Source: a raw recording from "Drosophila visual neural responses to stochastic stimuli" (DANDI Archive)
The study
The authors alter ion channel expression in single cell types of the living fly's motion-detection circuit, and ask how input timing relates to the speed tuning of motion detection. Direction-selective T4 (light edges) and T5 (dark edges) cells compare signals from neighbouring points in space. T4 receives excitation from Mi1 and Tm3 and inhibition from Mi4 and CT1.

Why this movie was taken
It is one of many recordings across manipulated and control flies, not chosen for its content, so it may be uneventful. This female carries RNAi against the potassium channel slowpoke in Mi1; the imaged cells are T4 and T5 in the optic lobe, expressing GCaMP6f (brighter when calcium rises). Two-photon, 930 nm excitation. Left: fluorescence, fixed contrast. Right: dF/F against each pixel's 25th percentile in this clip, from -37.4% (black) to +794.8% (white), dim pixels damped. The clip covers 0 to 59.69 s in 195 frames, each averaging 4 raw frames (about 0.31 s), from raw frames 1-780 of 12762. Times assume 13 Hz; a header says 3 Hz, taken as an error. Data appear already motion-corrected, which can leave black margins and jumps; 1 px smoothing. Visual stimuli were used, but their content and timing in this clip are not stored. Stripes or uniform flicker are probably stray stimulus light. Scale not recorded; orientation may be rotated or mirrored.

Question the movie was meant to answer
When and where does T4/T5 calcium change during a visual-stimulus session in a fly with this Mi1 manipulation?

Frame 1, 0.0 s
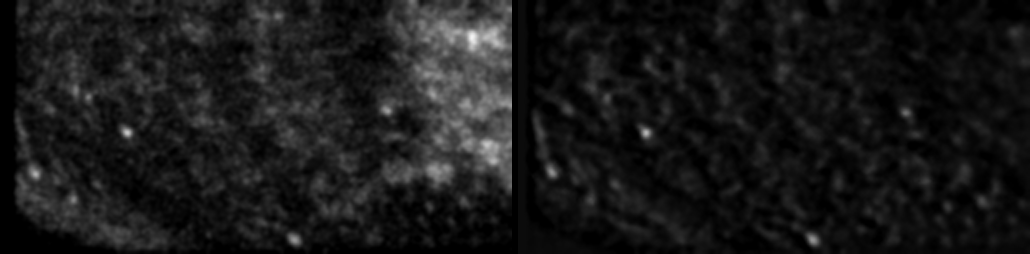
The T4 and T5 neurons are mostly quiet in this opening frame: GCaMP6f stays near each pixel's low reference level across the optic lobe. The exceptions are a few isolated puncta, visible in both raw fluorescence and dF/F, which may be brief calcium rises in single neurites or varicosities, though one frame cannot exclude noise or small tissue shifts. One neuropil region has much stronger resting fluorescence but no matching dF/F rise, so it probably reflects denser labelled processes or higher resting calcium. It could be lobula plate, where T4 and T5 axons end in four layers by preferred direction, but I can't confirm that here.

From other work, T4 dendrites sample Mi1, Tm3, Mi4 and CT1 in medulla layer 10, while T5 dendrites collect OFF signals in the lobula. Direction selectivity arises because neighbouring inputs arrive with different delays and signs. Slowpoke is a calcium-activated potassium channel that helps repolarise neurons, so reducing it in Mi1 could change the time course of T4's fast excitation, and hence its speed tuning. T5 lacks major Mi1 input and should be less directly affected. The movie can show when and where these cells respond, but without stimulus timing or a control fly it cannot isolate the knockdown's effect.

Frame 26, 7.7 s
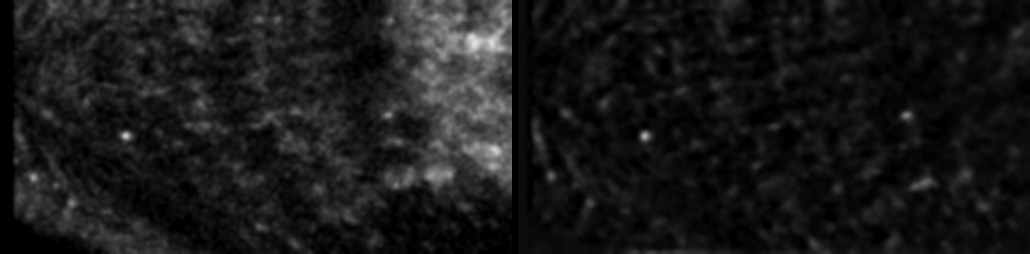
The T4 and T5 population stays near baseline for these 7.7 s. No wave or layer-wide calcium rise crosses the neuropil, and the strongly fluorescent region keeps its bright patches with only frame-to-frame flicker. Either no effective motion stimulus reached these cells' receptive fields, or their responses were too small to detect here. Quiet is plausible in both cases, because in other work T4 and T5 fire little without moving edges.

The main puncta persist throughout, so I correct my suggestion that they were brief calcium rises: a GCaMP6f transient from a short burst would largely decay within a second or two. They are more likely varicosities or neurites with sustained calcium or dense indicator, standing out in dF/F partly because tissue shifts relative to each pixel's reference. The punctum lost near the tissue's lower margin fits such a shift, since neighbouring structures move too. A faint streak along the bright neuropil's border lasts from 1.2 s, and it may also be edge displacement. Nothing here bears on the Mi1 knockdown.

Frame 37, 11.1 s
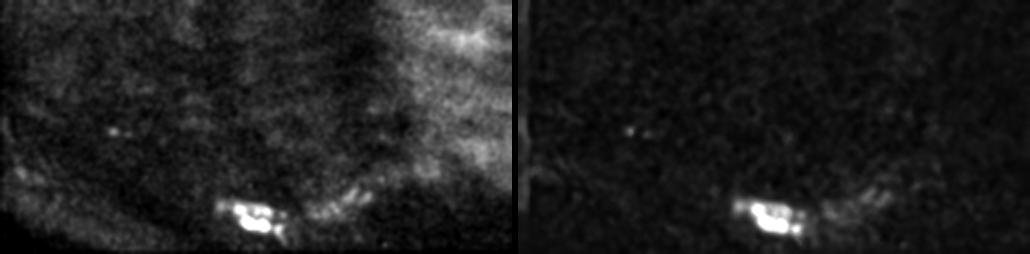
T4 or T5 neurites near the lower margin have probably begun to answer a visual stimulus here. Thin, kinked processes and a straight fibre beside this margin brighten from 8.3-8.6 s and fade by 9.8 s. Several puncta then emerge farther along the margin, and between 10.5 and 11.1 s they saturate, with a weaker patch beside them toward the bright neuropil. Background light also climbs from about 8.5 s, even in the nearly unlabelled space beside the neuropil. That is most likely stray light from a brightening screen, which would favour a light edge and so T4 over T5.

Brain movement explains this less well. The bright neuropil slides sideways by under 2% of the imaged width, but its fine pattern is as well preserved as in the quiet period, so the focal plane has hardly changed while the cluster goes from background to saturation. The long-lasting puncta shift with it and remain. A genetic-control fly also starts responding locally within the same second, which a chance movement of this brain wouldn't explain. The rest of the neuropil stays quiet, as expected if an edge has reached only one part of a retinotopic map.

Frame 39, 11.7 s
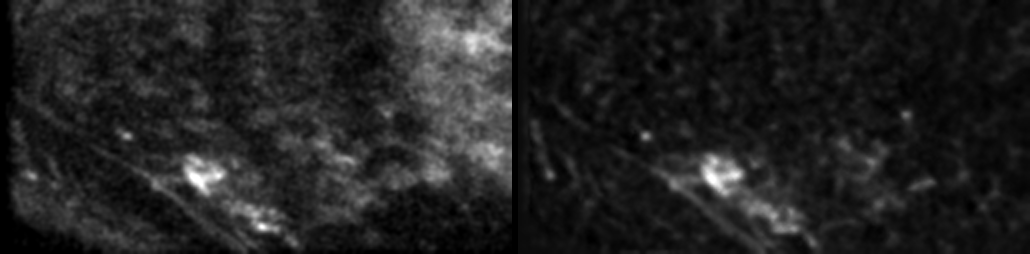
The calcium response is moving from one group of neurites to the next, as expected if a stimulus edge is passing across the retinotopic map of T4 or T5. At 11.4 s the first cluster is resolved as separate beads at the margin. By 11.7 s a hollow patch has lit up farther into the tissue, and only a fainter trail is left at the first site. The small punctum and the bright neuropil shift only slightly, so sideways motion of the brain can't account for the jump, and the neuropil's preserved pattern argues against a new focal plane.

The straight fibre along the margin lights up again in the place where it brightened from 8.6 to 9.5 s, after being near background at 11.1 s. It is therefore probably a neurite or a bundle that becomes active with the edge, not a new structure coming into focus. The hollow patch could be a ring of varicosities or axon terminals around an unlabelled gap. Background light keeps climbing, which still suits a light edge and T4, though the stimulus record is missing.

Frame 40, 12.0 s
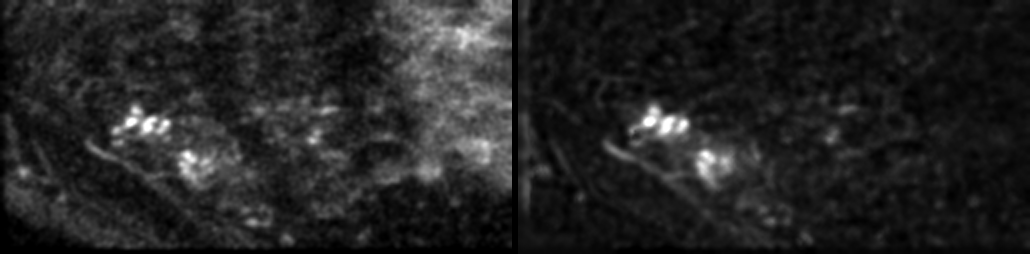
The wave of activity advances by one more step. Within one frame, four or so bright beads light up deeper along the line from the margin, near the small punctum, while the hollow patch dims and splits into lobes and the trail at the first site has nearly faded. T4 or T5 varicosities are thus switched on in order, each group decaying as its neighbour rises, which is what an edge crossing neighbouring points in space would produce.

A second, fainter set of spots nearer the bright neuropil brightens at about the same depth, so the stimulus seems to drive two strips of neurites in parallel. These could be different layers, or different compartments of the same cells, each holding its own map of visual space; I can't tell which here. The fibre by the margin stays bright with a bent end, probably as part of the active arbour. The bright neuropil keeps its pattern, so a change of focal plane remains a poor explanation, although small tissue shifts may alter outlines.

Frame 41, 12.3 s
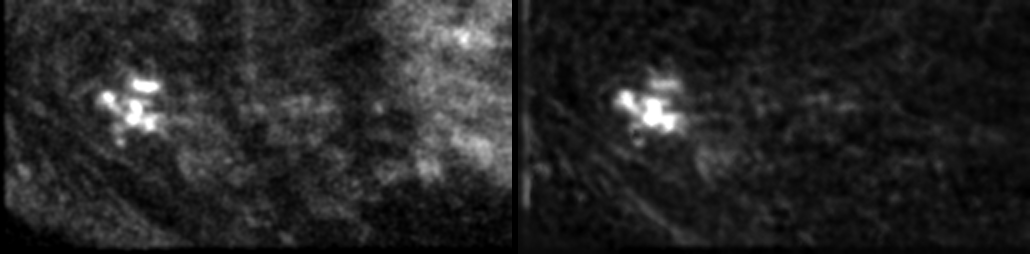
The activity keeps travelling inward at a steady pace. The active core has moved by about 12% of the imaged height in each 0.3 s step since 11.7 s. The lobed patch and the fibre now fade together, while the beads farther along grow into a larger, brighter group of partly fused lobes. A steady speed is what an edge moving at constant velocity across a retinotopic map would give, and calcium need stay raised at each site for only a frame or two.

Fading this fast is possible for GCaMP6f if each neurite is driven only briefly, and the averaging of four raw frames makes neighbouring steps look like a jump. A bar beside the lobes is as bright in fluorescence but weaker in dF/F, so something brighter usually occupies that place. The small punctum persists below the lobes, and its high reference may explain the dark-centred ring there. The strip of spots nearer the bright neuropil has also moved inward, level with the main group.

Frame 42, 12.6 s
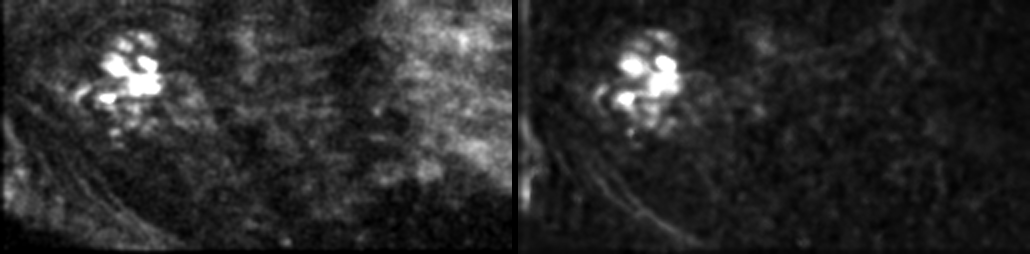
The wave reaches its widest extent so far, with many T4 or T5 varicosities raised at once in a rosette of rounded lobes. Within 0.3 s new lobes appear on the side away from the margin, the core grows, and dimmer elongated pieces and a curved arc light up around it, while the lobes on the margin side weaken. The centre of activity has moved inward by a further step of about the same size, so the rosette is the travelling front widening and not a stationary group.

Rounded profiles with dark gaps suit clustered terminals or large varicosities; small cell bodies can't be excluded. Thin parallel fibres along the margin brighten at the same time, and they could be active neurites or bundles serving these cells, although a slight tissue shift may sharpen them. A weaker patch nearer the bright neuropil has advanced in parallel and is now slightly ahead.

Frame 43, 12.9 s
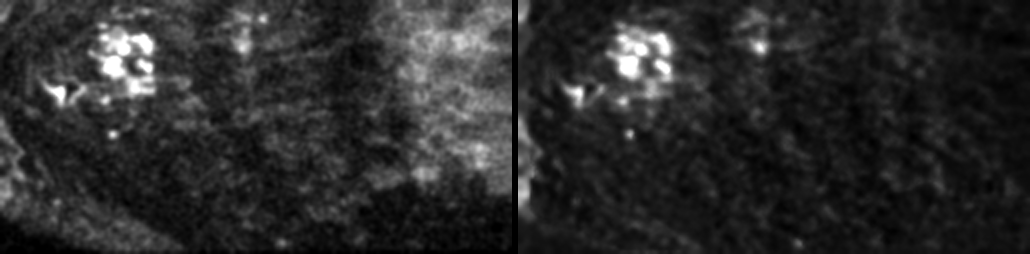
The wave moves on through the rosette, lighting new lobes on the side away from the margin while those on the margin side fade. The same region therefore looks rebuilt within 0.3 s: fused core lobes give way to separate ones around a dark gap, because different T4 or T5 varicosities are now at their peak. A bright, angular, branched profile replaces the arc toward the outer edge, and probably is a neurite branch point that the edge has just reached. Tissue at the outer edge brightens too, so the drive extends beyond the main strip.

A faint patch between the rosette and the bright neuropil sharpens into a small spot. It lies on the second strip, which continues to advance beside the main one. The long marginal fibres lose their signal as the front leaves that region, as would follow if they had been active. The bright neuropil's border shifts slightly, but its pattern is still recognisable, so movement adds only small changes of outline.

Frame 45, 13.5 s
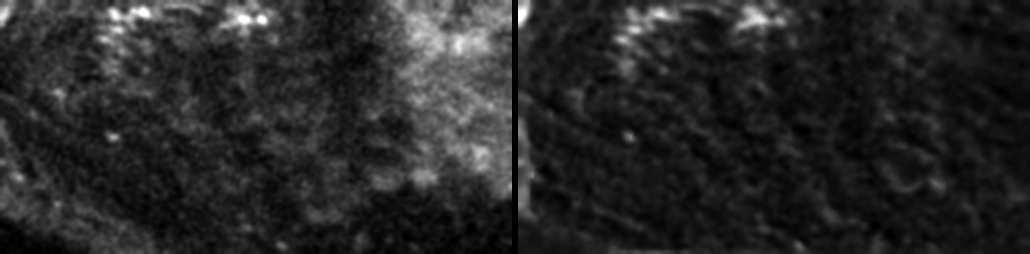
The wave of T4 or T5 calcium reaches the far end of both strips and starts to die away. By 13.2 s the second strip, between the rosette and the bright neuropil, saturates as a compact, lobed cluster at the same depth as the rosette's leading lobes. Between 12.9 and 13.5 s the lobes nearest the margin fade first and the farthest last, so decay follows the same order as onset. The two strips keep pace with each other, as two maps of the same visual space would under one moving edge.

The lobes dim while staying recognisable, which suits GCaMP6f decay. They stretch slightly along one slant and faint streaks cross the tissue, so the brain also shifts a little. With background light subtracted, the bright neuropil itself rises by about 15% at 13.2 s. That is far too small to show at this dF/F scale, and could be a weak response or light scattered from the saturated clusters. Background light has climbed throughout the wave, so a light edge, and with it T4, remains the likelier drive.

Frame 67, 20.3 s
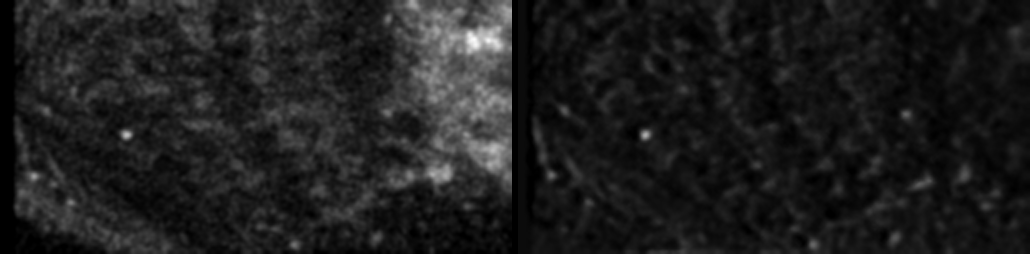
The T4 and T5 population has returned to rest. The rosette and second cluster are both gone by 14.8 s and don't return through 20.3 s. Typical sites stayed above half their peak for only about 0.6 s and fell to a fifth within about 0.9 s, which suits brief calcium rises reported by GCaMP6f. Background light nevertheless stays at its higher level, so the screen is probably still bright. The cells are thus silent under steady light and responded only while it was rising, as motion detectors should.

The remaining dF/F signals probably track small tissue shifts. The long-lasting punctum, the marginal fibres and a spot beside the bright neuropil are all conspicuous at 15.7 s, nearly vanish at 19.1 s and recover by 20.3 s, as the registered tissue edge moves away, back and away again, while the punctum's own brightness hardly changes. Calcium in such separate structures needn't follow brain position. This strengthens the displacement reading of the punctum over sustained calcium.

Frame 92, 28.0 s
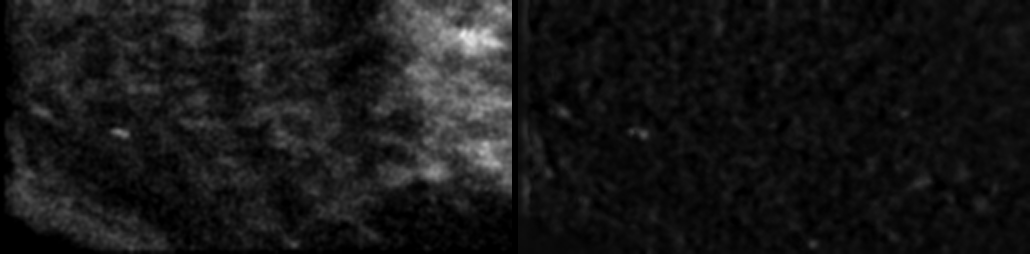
A second, weaker wave crosses the T4 and T5 neurites in the same direction as the first. Patches light up at the margin at 23.1 s, lobes deeper in at 23.7-24.0 s, and the rosette's old region at 24.6 s; all are near baseline by 25.5 s. Both strips take part again, at about the earlier speed, and a fibre running inward from the outer edge to kinked lobes is active at 24.0 s. The activity covers under half the area of the first wave.

This time background light falls, from about 21 to 26 s, so the screen is probably darkening. A dark edge moving the same way is then the likeliest stimulus, which would make this mainly a T5 response, where the first was mainly T4. The bright neuropil's pattern stays almost unchanged, so a plane shift doesn't explain the wave, and two other flies, one a genetic control, also respond at 23-26 s. The long-lasting punctum keeps its brightness; its dF/F weakens at 22.8, 26.8 and 28.0 s only as the tissue edge shifts. From 25.8 to 28.0 s the cells are quiet.

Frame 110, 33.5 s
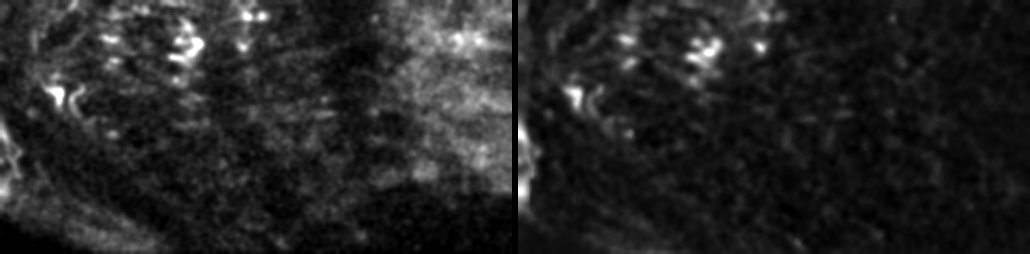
A third wave of T4 or T5 activity begins, and it starts at the opposite end of the map. The tissue is quiet until 32.3 s. A curved line near the outer edge and a faint line from the region of the long-lasting punctum brighten at 32.6-32.9 s. By 33.5 s several lobed clusters light up where the earlier waves finished, with a hooked process and a mesh at the outer edge. Background light is rising again from about 32 s, so a light edge moving the other way, acting mainly on T4, is the likeliest stimulus.

The main cluster lies in a strip of its own, beside the one used by the first two waves and nearer the bright neuropil. In other work each lobula plate layer receives T4 and T5 axons with one preferred direction (PMC5582866), so a switch of strip with a switch of direction is what neighbouring layers would give. The bright neuropil keeps its pattern and, after background is removed, gains about 6%, so no change of focal plane is needed. The punctum holds its place and brightness. Other flies respond in these seconds too, including a genetic control.

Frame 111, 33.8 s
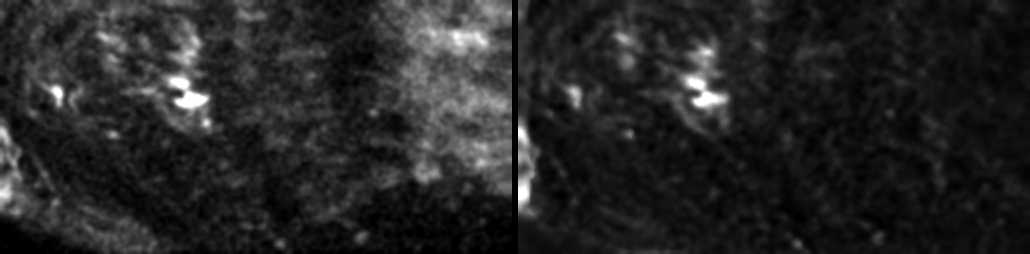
The third wave travels back toward the lower margin. Within 0.3 s the large lobed cluster loses most of its brightness, while two saturated, blunt lobes appear just beyond it along the same strip. These are probably the next T4 or T5 varicosities in the map, reached by the edge as the first ones decay. The separate cluster nearer the bright neuropil fades in the same step, so both strips hand over together, as they did in the earlier waves.

A thin curved process sharpens next to the new lobes, arcing away like a neurite that shares their activity. The hooked process dims roughly in place, as falling calcium would, and the mesh at the outer edge stays bright. The long-lasting punctum doesn't move, and the bright neuropil keeps its fine pattern, which argues against the tissue sliding through focus. Loss of the first cluster is fast, but each site was lit for only a frame or two in the earlier waves as well.

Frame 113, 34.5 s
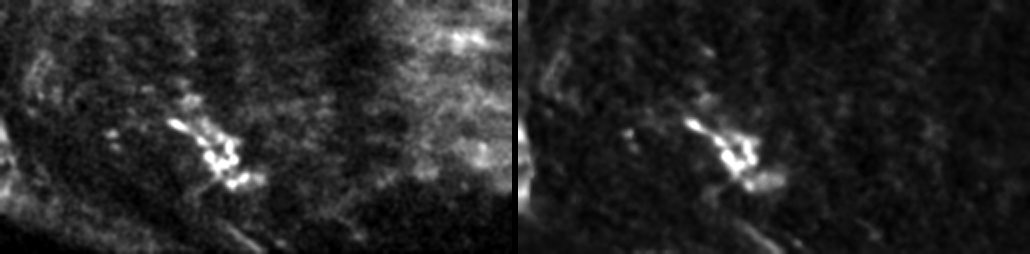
The wave continues toward the lower margin, lighting a connected chain of beads as it goes. The two saturated lobes fade nearly in place over about 0.6 s. At 34.2 s an elongated bead lights up on the course of the thin curved process, and by 34.5 s it joins a chain of beads closing around a dark gap, with a blurrier patch at the leading end. Calcium rising and falling in a branched, varicose neurite, or in neighbouring ones, explains both the lasting bead and the gradual fading.

On the second strip, nearer the bright neuropil, weaker activity advances in parallel. A straight paired fibre near the margin brightens, and the hooked process gives way to a faint, elongated outline. Both may be active neurites seen at another phase, with small tissue shifts altering their outlines. The long-lasting punctum remains. The bright neuropil is up by 6-9% after background is removed and keeps its pattern, so this is a local wave over a steady tissue.

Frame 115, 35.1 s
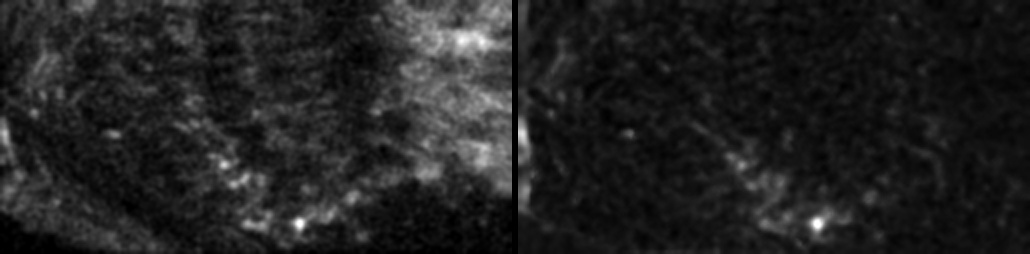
The third wave arrives at the lower margin, where the first one began. The elongated bead and much of the beaded loop dim from 34.5 s, while the patch at the leading end brightens and resolves into lobes at 34.8 s. By 35.1 s the bead and lobes remain faintly recognisable almost where they were, as expected if calcium falls in stationary neurites. A spot near the lower margin appears at 34.8 s and saturates by 35.1 s, flanked by weaker patches reaching toward the bright neuropil.

The order is the reverse of 11 to 13.5 s, over a similar time. Movement of the brain would have to run backward through the tissue while leaving the bright neuropil and the long-lasting punctum in place, whereas an edge moving the opposite way needs nothing more. In a genetic-control fly, too, activity crosses in one direction in the first two waves and in the opposite direction here. T4 is still the likelier source, because background light is rising.

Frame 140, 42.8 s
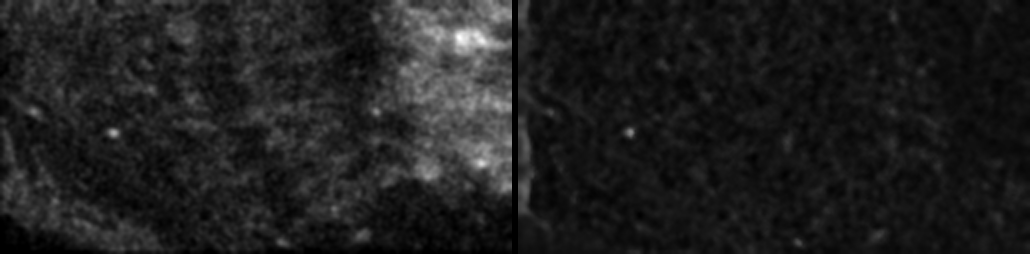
The wave ends at the lower margin, then a separate group at the outer edge brightens and fades more slowly. At 35.4 s four beads light up near where the first wave began, with a string of spots running along the margin toward the bright neuropil, and both fade by 36.3 s. From 36.6 s the outer-edge tissue brightens, first on its inner side and then lower down. By 37.5 s a rounded, lobed group and a thin fibre beside it are bright. They keep their places while dimming at 38.8 s, and are near baseline by 40.3 s.

These outer-edge sites stay above half their peak for about 1.5 s, more than twice as long as the neurites in the waves, so calcium lasted longer there. The lobes, some with dark centres, could be cell bodies with an emerging fibre, where calcium clears slowly, or neurites seeing the last part of the edge, as background light rises until about 38 s. From 40.3 to 42.8 s the cells are silent although the background stays bright, again as expected of motion detectors in steady light. The bright neuropil's pattern doesn't change.

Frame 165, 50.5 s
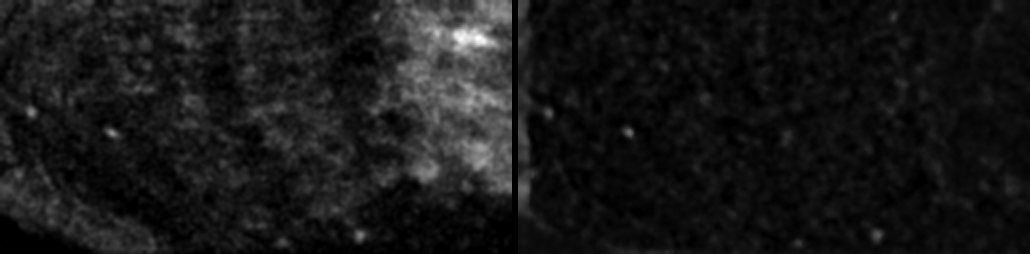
A fourth wave crosses the T4 and T5 neurites in the same direction as the third, but more weakly. It starts deep in the tissue at 45.2 s, saturates a few beads at 46.2 s, and reaches the lower part of two roughly parallel strands by 46.8 s. Only a kinked remnant is clear by 47.4-48.0 s. The front moves along both strips toward the lower margin. Background light falls from about 44.5 to 49 s, so a dark edge is the likeliest stimulus and T5 the likelier source.

The main strip is the one used by the third wave, and hardly overlaps the strip of the first two. Light-edge and dark-edge responses to one direction thus share a strip, and the opposite direction uses its neighbour. That fits other work, in which T4 and T5 cells with the same preferred direction project to the same lobula plate layer (PMC5582866). The strip nearest the bright neuropil answered both directions. Several beads coincide with faint structures seen before and after, and the bright neuropil's pattern is unchanged, so the varicosities lit up in place. From 48.3 to 50.5 s the cells are quiet in dim light.

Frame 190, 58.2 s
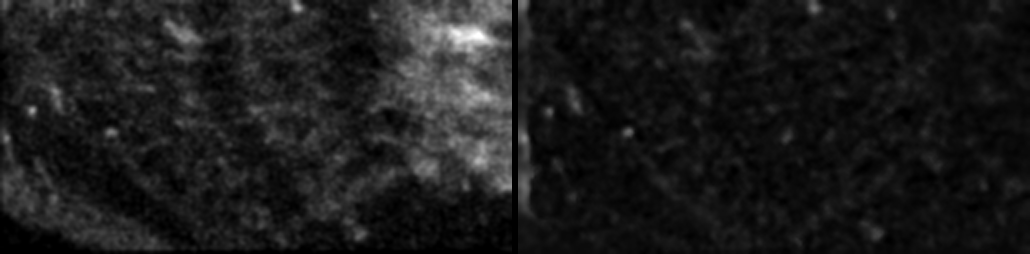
The T4 and T5 population stays quiet until 55.7 s, in dim background light, and then a weak brightening begins as that light starts to rise again at about 56.6 s. A straight fibre between the long-lasting punctum and the lower margin is visible from 56.6 to 57.8 s and has faded by 58.2 s. From 57.8 s an elongated patch and a spot deeper in the tissue, and a short curved process near the outer edge, brighten modestly.

The fibre lies where it lit up at 8.6-9.5 s, almost exactly 48 s earlier, and it brightened at 32.6-33.2 s too, each time as the background was rising. It is near baseline in the quiet periods between. That makes it an early responder to a repeating stimulus, probably a T4 neurite or bundle. The bright neuropil keeps its pattern and the puncta keep their places, so no change of plane is needed, though the long-lasting punctum dims slightly. Without the stimulus record the timing can't be tied to a particular edge position, and nothing here isolates the Mi1 knockdown.

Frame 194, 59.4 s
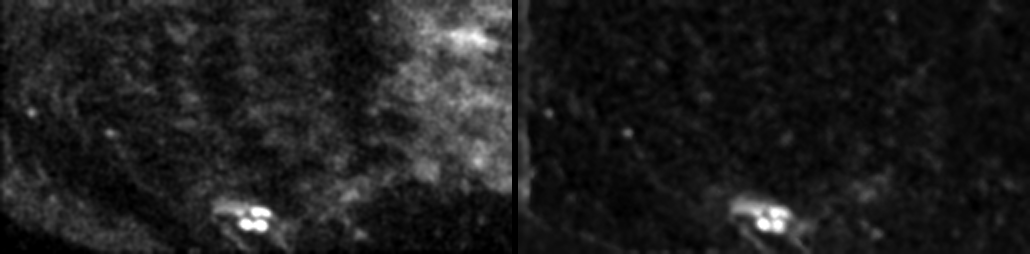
The T4 or T5 varicosities at the lower margin respond again, in nearly the pattern seen when the first wave began. A compact group of beads goes from background to saturation between 58.8 and 59.1 s, a weak patch toward the bright neuropil brightens with it, and by 59.4 s one bead has become a broad, curved streak while thin fibres appear on the margin side. The picture at 59.4 s matches that at 11.1 s closely, beads and weaker patch alike.

A recurrence of the same cells in the same state, on rising background light, is what a repeated light edge would give. The long-lasting puncta and the bright neuropil keep their layout, so the beads rose in place. The streak and fibres are probably connected neurites being recruited as the edge moves on. The elongated patch and curved process seen at 58.2 s faded by 58.8 s, so they belong to an earlier, weaker phase of the response, as the kinked processes did before the first wave.

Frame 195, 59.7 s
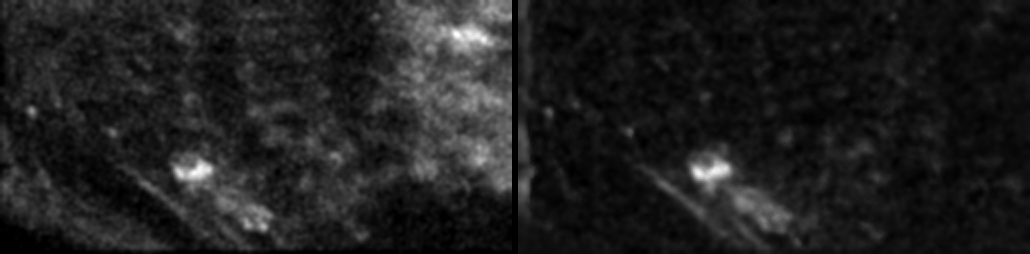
The wave moves inward, as it did in the first sweep. Within 0.3 s the saturated beads give way to a dim, lobed trail, a bright U-shaped profile with a dark centre lights up farther into the tissue, and straight fibres brighten along the margin. This repeats 11.7 s, exactly 48 s earlier, in place, shape and order, so the stimulus has most likely started a new cycle with the same light edge.

T4 and T5 calcium driven by a moving edge explains this better than brain movement. A second fly with the same Mi1 knockdown also repeats its own pattern after 48 s, and a genetic control has its first four waves at nearly the same times. Loss of the beads' brightness in one frame is fast, but the earlier waves decayed as quickly. The bright neuropil keeps its pattern and shows no broad rise at this scale. Because control flies sweep in the same way, the wave itself isn't an effect of the knockdown, and judging speed tuning would need known edge speeds and matched controls.

